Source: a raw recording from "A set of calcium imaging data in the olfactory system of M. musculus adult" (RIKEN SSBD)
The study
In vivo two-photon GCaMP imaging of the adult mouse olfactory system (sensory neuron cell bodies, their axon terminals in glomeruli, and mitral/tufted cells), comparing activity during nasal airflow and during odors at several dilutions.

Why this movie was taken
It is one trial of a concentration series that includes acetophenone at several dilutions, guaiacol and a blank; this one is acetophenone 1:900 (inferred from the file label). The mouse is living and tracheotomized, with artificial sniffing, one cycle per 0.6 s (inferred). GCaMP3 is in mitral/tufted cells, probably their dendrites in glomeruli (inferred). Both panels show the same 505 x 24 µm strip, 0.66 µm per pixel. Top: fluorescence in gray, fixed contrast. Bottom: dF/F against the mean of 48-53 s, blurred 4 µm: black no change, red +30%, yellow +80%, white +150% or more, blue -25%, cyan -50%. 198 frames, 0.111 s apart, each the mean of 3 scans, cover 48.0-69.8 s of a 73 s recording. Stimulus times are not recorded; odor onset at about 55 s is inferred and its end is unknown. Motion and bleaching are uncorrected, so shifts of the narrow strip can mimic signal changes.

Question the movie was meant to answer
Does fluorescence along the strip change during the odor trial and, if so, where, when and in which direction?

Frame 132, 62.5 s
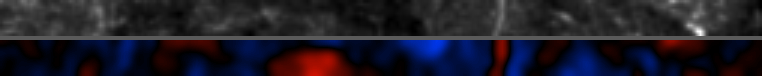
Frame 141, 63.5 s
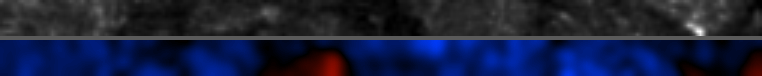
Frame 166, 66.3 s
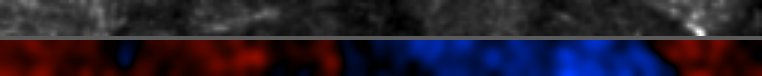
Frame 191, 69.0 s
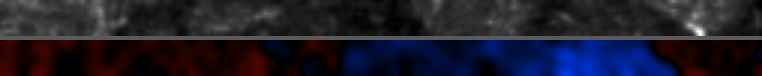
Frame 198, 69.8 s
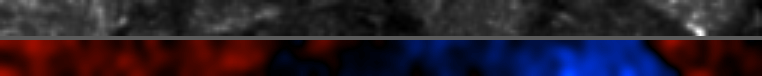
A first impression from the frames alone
Strongly excited tufts leave a long negative after-image and lose their sniff rhythm. Seen: after excitation collapses by about 62.5 s, dF/F across the former footprint of the large patch goes to about -10 to -15%. Beside the border it stays there to 69.8 s, reaching about -20%. The undershoot ends at the same oblique border that bounded the excitation, and tissue just across it swings up with each sniff. Known: GCaMP3 decay is far too fast to explain 7-8 s. Inferred: the airflow-driven input to these glomeruli is missing, through adapted or presynaptically inhibited sensory axons, or through hyperpolarized mitral/tufted cells. If airflow and odor excite the same sensory neurons, adaptation to odor would also remove the airflow drive. By the notes, the 1:2700 trial repeats this but 1:100 does not, so it does not simply grow with dose.

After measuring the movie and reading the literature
After strong odor, some glomeruli stop following sniffs
In one mouse, most olfactory bulb patches strongly excited by an odor dipped below their resting level when it ended, and in three of eleven such cases the patch nearly stopped following the artificial sniff until the movie ended about seven seconds later.

First, the limits. The test that the first reader's mechanism needs, imaging sensory input, cannot be run here, and one test came out against treating lost rhythm as separate evidence: across patches the rhythm shrinks whenever mean fluorescence falls (Spearman 0.71), including in patches inhibited during odor. This is one mouse, one trial per condition, with thresholds set after looking.

What is seen is solid. At rest, mitral/tufted dendrites follow the sniff at 1.67 Hz. After acetophenone 1:900, the border side of the large patch (F) drops from a rhythm of 11.4% to 0.7-1.4%, near noise, and stays about 31% below baseline on the gray panel (about 14% on the colour panel) until the movie ends. The other side, E, is less affected and recovers partly.

Of 11 excited patch-trials with a measurable resting rhythm, 8 undershot, 5 fell below a quarter of their rhythm, and 3 stayed there: F at 1:900 and 1:2700, and E at 1:100. Among 21 patch-trials not excited above the cutoff, 4 undershot and 1 fell below a quarter, a patch excited just under the cutoff. Exceptions matter: F escapes after 1:100, guaiacol leaves B excited, and E at 1:2700 dips but keeps its rhythm.

Image handling is an unlikely cause. The narrow excerpt is uncorrected for motion, but the F rhythm is in phase and scales with brightness, while A and G keep their rhythm in the same frames. Averaging three scans (0.11 s) blurs a 0.6 s cycle equally everywhere. Offset treatment changes percentages, not ratios. F is back to baseline in the later 1:2700 trial, which speaks against bleaching. The excerpt stops at 69.8 s, so recovery time is unknown.

The dip goes with excitation of the patch. G dips after 1:100, the only acetophenone dose opened that excites it. A, inhibited by acetophenone, resumes within 1-2 s, but dips after guaiacol excites it.

Mechanism is untested. Sensory adaptation fits E, which deepens with dose, and the nearest opened paper, PMC4585128, which finds peripheral habituation of glomeruli after odor. It fits F poorly: F barely adapts during 1:900 before going silent, and adapts strongly during 1:100 yet escapes. Slow inhibition within the glomerulus is as likely. Lingering odor may explain the escape.

Post-odor suppression is a known kind. What may be new is its near-complete, dose-dependent hold on the sniff rhythm of particular glomeruli; the likely source paper could not be read and may plot it.

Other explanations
1. Intrinsic or intraglomerular inhibition of mitral/tufted cells. For: patch-confined; F silent though its odor response hardly adapted; rhythm loss goes with lowered mean just as in odor-inhibited patches. Against: 7 s without recovery is long for most such currents. About 0.4; not separable from loss of input.
2. Lateral inhibition. Against: A and G, beside excited tissue, regain rhythm at once at 1:900. About 0.05 as main cause; release from it may aid the F rebound at 1:100.
3. Lingering odor. May explain the F escape at 1:100 and the long guaiacol after-excitation. It does not easily explain F silence, as 1:2700 excites F by about +225%. About 0.1.
4. Motion, focus, bleaching. Rejected: about 0.02.
5. Change in sniffing. Rejected: A keeps 15.5% rhythm at the same moment.

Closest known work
Nearest opened: PMC4585128 (passages read). GCaMP2 mitral/tufted glomeruli habituate after 30 s odor, recover in about 6 min, attributed to peripheral adaptation. Same: after-effect in excited glomeruli. Differs: it tests later odor responses, not resting level or sniff rhythm.
PMC8059884 (passages read): suppressed mitral/tufted calcium often accompanied by reduced glutamate; adapted sensory input offered as one reason. Differs: its suppression window ends 0.5 s after odor.
PMC13116878 (passages read): airflow-driven basal glomerular activity varies and falls with a plugged nostril; no few-second odor after-silence in passages read.
PMC3610170, PMC3578271, PMC5719977, PMC5890244, PMC5179112: passages read, no match.
Memory only, unopened: Patterson et al. 2013 PNAS on odor afterimages; Grosmaitre 2007 and Connelly 2015 on shared odor and mechanical transduction.
Left as new: glomerulus- and dose-dependent near-loss of the sniff rhythm for about 7 s, in one mouse.

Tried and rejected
Rejected as explanations: motion (gradient R2 0.09 against gain 0.94), bleaching, global sniff failure.
Measurements against my reading: 3 of 11 excited, beating patch-trials do not fall below -10%: F at 1:100 (-5%, later +17%), C at 1:2700 (-4%), B with guaiacol (+83%). Two undershoot but keep rhythm: D at 1:2700 (ratio 1.40) and E at 1:2700 (0.81, later 1.40). Patch C at 1:100 and 1:900, excited +286 to +315%, has too little rhythm to score and no undershoot. Unexcited D and E also lose some rhythm with guaiacol (0.40-0.78), with no undershoot. 4 of 21 non-excited patch-trials dip below -10%: B at 1:100, D at 1:100, D at 1:900 (the last two just under the +50% cutoff) and B in the blank. The blank drifts by about 10% in mean, so dips near -10% are weak evidence. Column-wise correlation of odor response with rhythm loss: -0.74 and -0.73 at 1:900 and 1:2700, only -0.39 at 1:100, absent with guaiacol (+0.16), and -0.40 in the blank though with ratios of 0.9-1.0. Rhythm tracks mean level in general (0.71). An intermediate dilution could not be opened.

